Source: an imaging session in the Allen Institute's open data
# A motionless picture keeps recruiting visual neurons for seconds

A striped pattern appears on a screen and stays there, perfectly still. One might expect the visual cortex to announce it and then fall quiet. In the running mouse described here, the announcement was only the beginning. A third of the neurons that signalled the pattern took seconds to get going, and they ended up more active than the neurons that had answered at once. The previous pattern lingered underneath as a faint negative. And when the mouse stopped running, the neurons that still told two vertical patterns apart largely traded places, although nothing about the patterns had changed.

These slow events are visible because the first stage of this animal's training leaves each picture on the screen for about seven seconds, far longer than the flashes used later. All measurements below come from one session in one mouse.

## The circuit and the experiment

The primary visual cortex receives signals from the eye by way of the thalamus. They arrive mainly in layer 4 and pass up to layers 2 and 3, where excitatory neurons respond to edges of particular orientations and inhibitory neurons regulate how strongly. Some neurons, classically called simple cells, also care exactly where the light and dark parts of a pattern fall. Others, the complex cells, tolerate shifts in position.

The mouse, an adult female, made the calcium indicator jGCaMP8s in neurons of all kinds, anchored to ribosomes so that it stays in cell bodies. A two-photon microscope followed 3,656 neurons about 9.5 times a second, at eight depths from 36 to 340 µm in a column 400 µm wide. This spans layers 1 to 3 and may touch layer 4. Most of the cells should be excitatory, but their types are unknown. Activity is given as the percentage rise in fluorescence above baseline (ΔF/F), an indirect measure of firing.

For 30 minutes the head-fixed mouse faced a grating that switched between vertical and horizontal every 6 to 12 seconds, with no gap. Each of the 244 changes brought a free drop of water. Five minutes of grey screen came before and after, followed by a short repeated film. There were four gratings, two of each orientation, one turned half a circle from the other. The images themselves were not available, so which pair was vertical rests on the usual convention for angles. The published protocol uses stationary gratings with a black-white edge centred on the screen (Groblewski and colleagues, 2020), so I take each pair to be a still picture and its photographic negative.

The mouse gave no sign of linking change to water. Only 9% of drops were followed within a second by a touch on the spout, which is chance level. Most touches (83%) came during sprints that filled just 14% of the time, so they may not have been licks at all. The mouse ran for 60% of the half hour, typically at 36 cm/s, and otherwise rested. It ran through 104 presentations and rested through 58. The first three findings describe the running animal.

## Four gratings recruit four separate teams

In all, 1,327 neurons (36%) held a clear preference for one grating, exceeding their average for the other three by at least 10% ΔF/F. They formed four intermingled groups of 253 to 497 cells, which I will call teams. The team for a grating's negative is its twin.

Orientation alone did not drive these cells. From two seconds onward, in presentations not used to assign them, they averaged 34% ΔF/F for their own grating, 4% for the perpendicular gratings and 3% for their own grating's negative. Only 9% answered the negative even half as well. Among cells picked purely for preferring an orientation, that share was still only 21%.

Team members made up 10% of neurons in the two shallowest planes and 50% in the three deepest. Another 10% of all neurons responded at the moment of change without joining any team.

The sustained picture is thus carried mostly by cells that behave like simple cells. They are commonest near the thalamic input, although orientation-preferring cells that tolerated the negative were no rarer there. A likely reason for the strictness of the teams is that a motionless grating offers only one lasting signal: steady light on some patches of retina and steady dark on others. Cells whose inputs match that layout stay driven, and the negative supplies exactly the wrong input.

## A third of each team arrives late

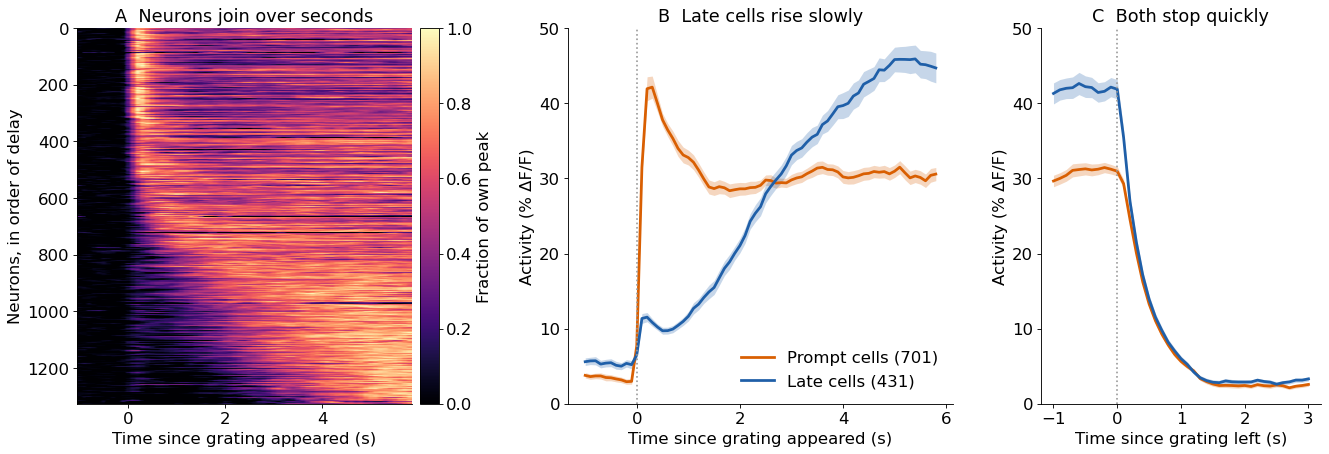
Team members started at very different times (panel A), and each kept its place in the order. Delays measured in two separate sets of presentations had a rank correlation of 0.82.

Some 701 prompt cells (53%) reached half their peak within half a second. As a group they were halfway up in 70 to 100 ms, peaked near 40% ΔF/F and settled at 30%. Another 431 late cells (32%) needed more than 1.5 seconds, with a median of 2.4 seconds. They gave a small twitch at the change, sat at 10% through the rest of the first second, and then climbed to 44% by four to six seconds (panel B). During the longest presentations they held about that level out to nine seconds. The remaining cells fell in between, so the two labels mark the ends of a range.

Late cells trailed prompt cells in all 51 presentations tested. They made up 30 to 35% of every team and occurred throughout the column, and neighbouring cells hardly shared delays. Meanwhile the whole population passed through a trough. Its mean activity jumped from 7% to 12% at a change, sank to 4.5% at 1.5 seconds, and then recovered to 7%. This was more than a gap between the old team and the new. Cells in no team fell from 4.5% to 2% and supplied about half of the dip, which suggests a general suppression after each change or its accompanying drop of water.

A sluggish indicator does not explain the climb. When their grating vanished, late cells lost half their signal in 0.3 seconds, as quickly as prompt cells (panel C), and they followed the film just as briskly. The tissue around them hardly brightened. They climbed just as far when the mouse was slowing down. Nor do they seem to be anticipating water: each climbed only for its own grating, though all four led to a drop, and the delay stayed about the same across the half hour.

Other work has found that about as many layer 2/3 pyramidal cells gain strength as lose it during ten seconds of a drifting grating. The direction depends on the balance of inhibition from parvalbumin and somatostatin interneurons (Heintz and colleagues, 2022). The late cells here may be that sensitizing population, responding without motion on the screen. My guess is that a change recruits inhibition that wears off over seconds and releases cells one after another.

One observation hints that the delay is not built into the cells. The session's very first grating followed a grey screen, and its late cells reached 37% within the first second. In 53 later showings of that grating they never exceeded about 17% so early. The delay may therefore be imposed partly by the preceding pattern. But this was a single, novel event. It was also the only grating that came without water, the mouse stopped dead at the sight of it, and prompt cells responded unusually strongly too. The population's burst remained about twice its later size during the first six changes.

## The departed grating leaves a negative

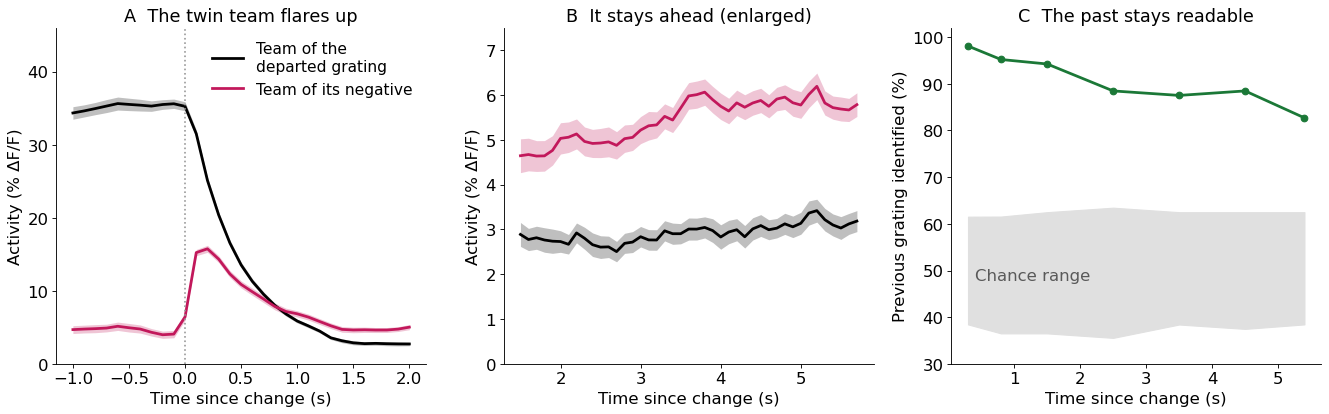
When a grating disappeared, its twin team flared from 4% to 14% ΔF/F, although the twin's own grating was nowhere on the screen (panel A). This was more than a general reaction to change, since the twin of the incoming grating reached only 8%. The flare makes sense from the retina's side. Removing a pattern brightens what was dark and darkens what was bright, the same change that adding its negative would produce.

More surprising is how long the imbalance lasted. Four to six seconds into the next grating, the twin team stood at 5.8% and the departed grating's own team at 3.1% (panel B). The twin was ahead in 84 of 104 presentations, and the effect held for each of the four teams. Leftover calcium cannot produce this, because it would favour the cells that had just been active.

The trace was small but informative. With the current grating held the same, the population revealed which of the two possible gratings had come before it in 88% of presentations at four to five seconds, and in 83% just after five (panel C). Chance lay between 38 and 62%, and in the fewer resting presentations the late trace was unreadable (53%). The same activity said nothing about which grating would come next. History also altered the new team's response: 17 to 23% of its cells depended on the predecessor in the first 0.4 seconds, and 3 to 7% still did after four seconds, where 1% would by chance.

This resembles a negative afterimage, and the probable cause is adaptation to steady light and dark, which could begin in the retina. Fatigue of the recently active cortical cells would contribute in the same direction. Indeed, the twin's late activity was about what team cells showed on a grey screen, so the lasting part may be mostly suppression of the old team. Whether the mouse saw an afterimage is unknown.

## At rest, the vertical teams trade places

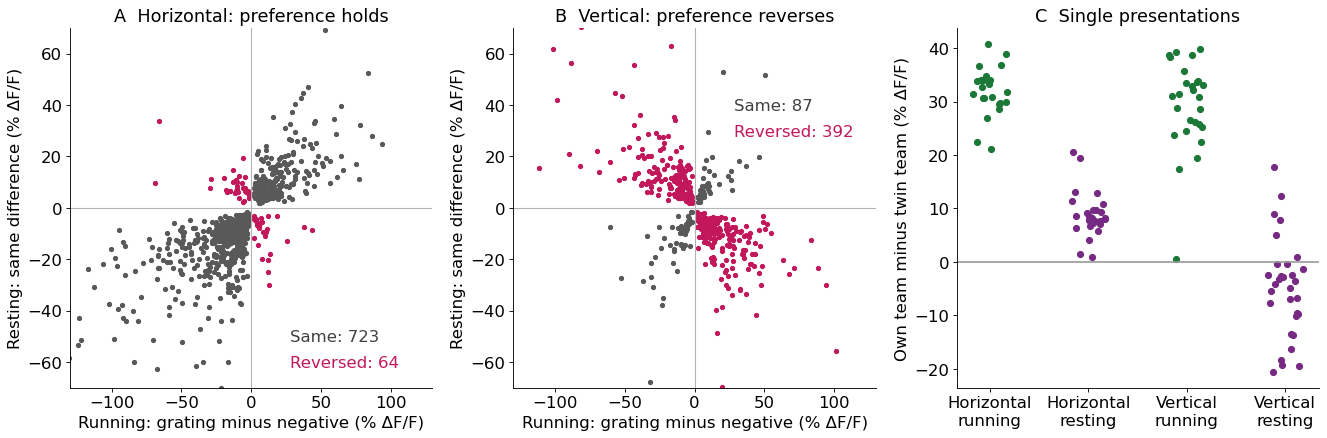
Running is known to strengthen visual responses. Here it also reversed many cells' preferences, for one orientation only.

Among 787 neurons that distinguished the two horizontal gratings both during running and at rest, just 8% changed their preference between the states (panel A). Of the neurons that distinguished the two vertical gratings during running, only about a quarter still did so at rest. Among these 479, 82% reversed their preference (panel B). A cell that favoured one vertical grating in the running mouse favoured its negative in the resting mouse.

The reversal was visible in single presentations (panel C). During running, a grating's own team beat its twin in all 51 cases tested. At rest it still won all 27 horizontal presentations, but only 6 of 31 vertical ones. The reversal recurred across the half hour, appeared at every depth from 74 to 340 µm, and was present within 0.4 seconds of a change. Orientation preference itself survived: 89% of cells tuned in both states kept it.

Neither a general change in gain nor movement of the brain under the microscope should reverse one pair of gratings and spare the other. A sideways shift of the eye would do precisely that. Moving the gaze by about one bar's width puts dark vertical bars where light ones were, while horizontal bars merely slide along their own length. Eye movements in head-fixed mice are known to be mostly horizontal, with saccades of roughly 10 degrees (Zahler and colleagues, 2021).

My guess is therefore that this mouse held its eye in one position while running and in another while resting. No eye measurements were available to confirm it. If it is right, the neurons never changed their tuning and were faithfully reporting a shifted retinal image.

The resting pattern was not an exact mirror image, however, and the population as a whole stayed unambiguous. A weighted sum of the cells fitted only to the running mouse named the vertical grating in just 41% of resting presentations. One fitted to both states was right in 96% of new presentations, without being told whether the mouse was running.

## Running amplifies the picture, and some cells move first

Running roughly doubled the responses to horizontal gratings, which escaped the reversal. Cells chosen with equal weight on both states averaged 41% ΔF/F during running and 19% at rest. The gap was wider in the teams, which were chosen during running (34% against 12%), and narrower in cells chosen at rest (36% against 26%). With equal numbers of presentations in each state, about 1,400 neurons were clearly selective for one of the four gratings during running and about 710 at rest. Once the mouse was moving, speed mattered little. Horizontal late cells still climbed at rest, from 4% to 17%, so running is not required for the slow build-up.

Running did not simply excite the cortex. With a grating on the screen, it raised mean activity from 3.5% to 6.6%. With a grey screen, it lowered mean activity, from 5.4% to 4.3% in the first grey period and from 4.9% to 3.4% in the second. The contrast between pattern and blank thus depended heavily on locomotion. This fits reports that running raises visual gain through disinhibition and makes responses more sustained (Heintz and colleagues, 2022; Horrocks and colleagues, 2024). A wider pupil could also contribute.

A minority of 253 neurons (7%) were excited by running with either a grating or a grey screen. They were rare near the surface, about 3% of cells at 74 to 113 µm, and reached 11 to 15% below 300 µm. Their activity rose before 34 of 41 running bouts. Between 0.6 and 0.15 seconds before the wheel moved, they had already made about a fifth of their eventual rise, while the other neurons had risen about a third as much. They did not rise at matching moments when the mouse stayed still. These cells probably receive an arousal or motor-related signal that precedes the first step, although small postural movements could have gone undetected.

## At rest, a grating sets the column pulsing

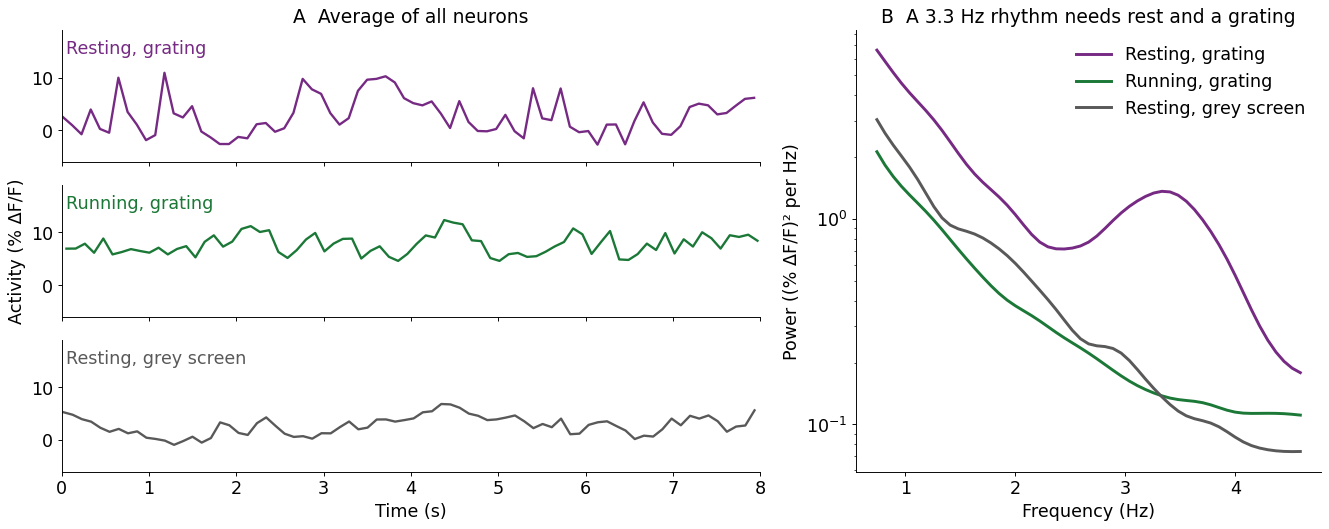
When the mouse rested in front of a grating, the steady activity of the running state broke into surges and lulls, interrupted by trains of quick pulses (panel A). The pulses came at 3.3 Hz, in bouts typically lasting about 1.2 seconds. Power near that frequency was seven times greater than during running, and seven times greater than during rest before a grey screen (panel B).

The rhythm occupied 29% of resting time with a grating, against 1% with the grey screen and 4% with the film. It filled about 40% of the first second after a change and still about 30% of the time at four to six seconds, so it was more than ringing from the change itself. Cells at all eight depths pulsed nearly in step.

Such uniformity could signal an artefact, and some of the pulse in any one cell is probably shared background light. It was about twice as large in cell bodies as in the surrounding tissue, but cell bodies were also about twice as bright. The better evidence for a neural origin is that each team pulsed 22 to 30% more strongly when its own orientation was showing. Water was delivered only during gratings, so a role for it cannot be excluded.

Visually evoked oscillations of 3 to 5 Hz are known in mouse visual cortex, where they reduce responsiveness (Einstein and colleagues, 2017), and a similar rhythm has been tied to stimulus familiarity (Gao and colleagues, 2021). Here the rhythm did not grow within the half hour. It filled 33% of the first quarter of resting time and 27% of the last. A plausible source is the loop between thalamus and cortex, which may fall into bursting when steady visual drive meets low arousal.

## What this column is reporting

Before any sign of learning the task, this patch of cortex already responded to the same grating in many ways. Which cells were active depended on how long the grating had been there, on what had preceded it, and on whether the mouse was running. Prompt cells marked the arrival of a pattern, late cells its persistence, and the balance between twin teams its predecessor. If later training produces ramping activity or sensitivity to the previous stimulus, those signals will have to be measured against what the circuit was already doing here.

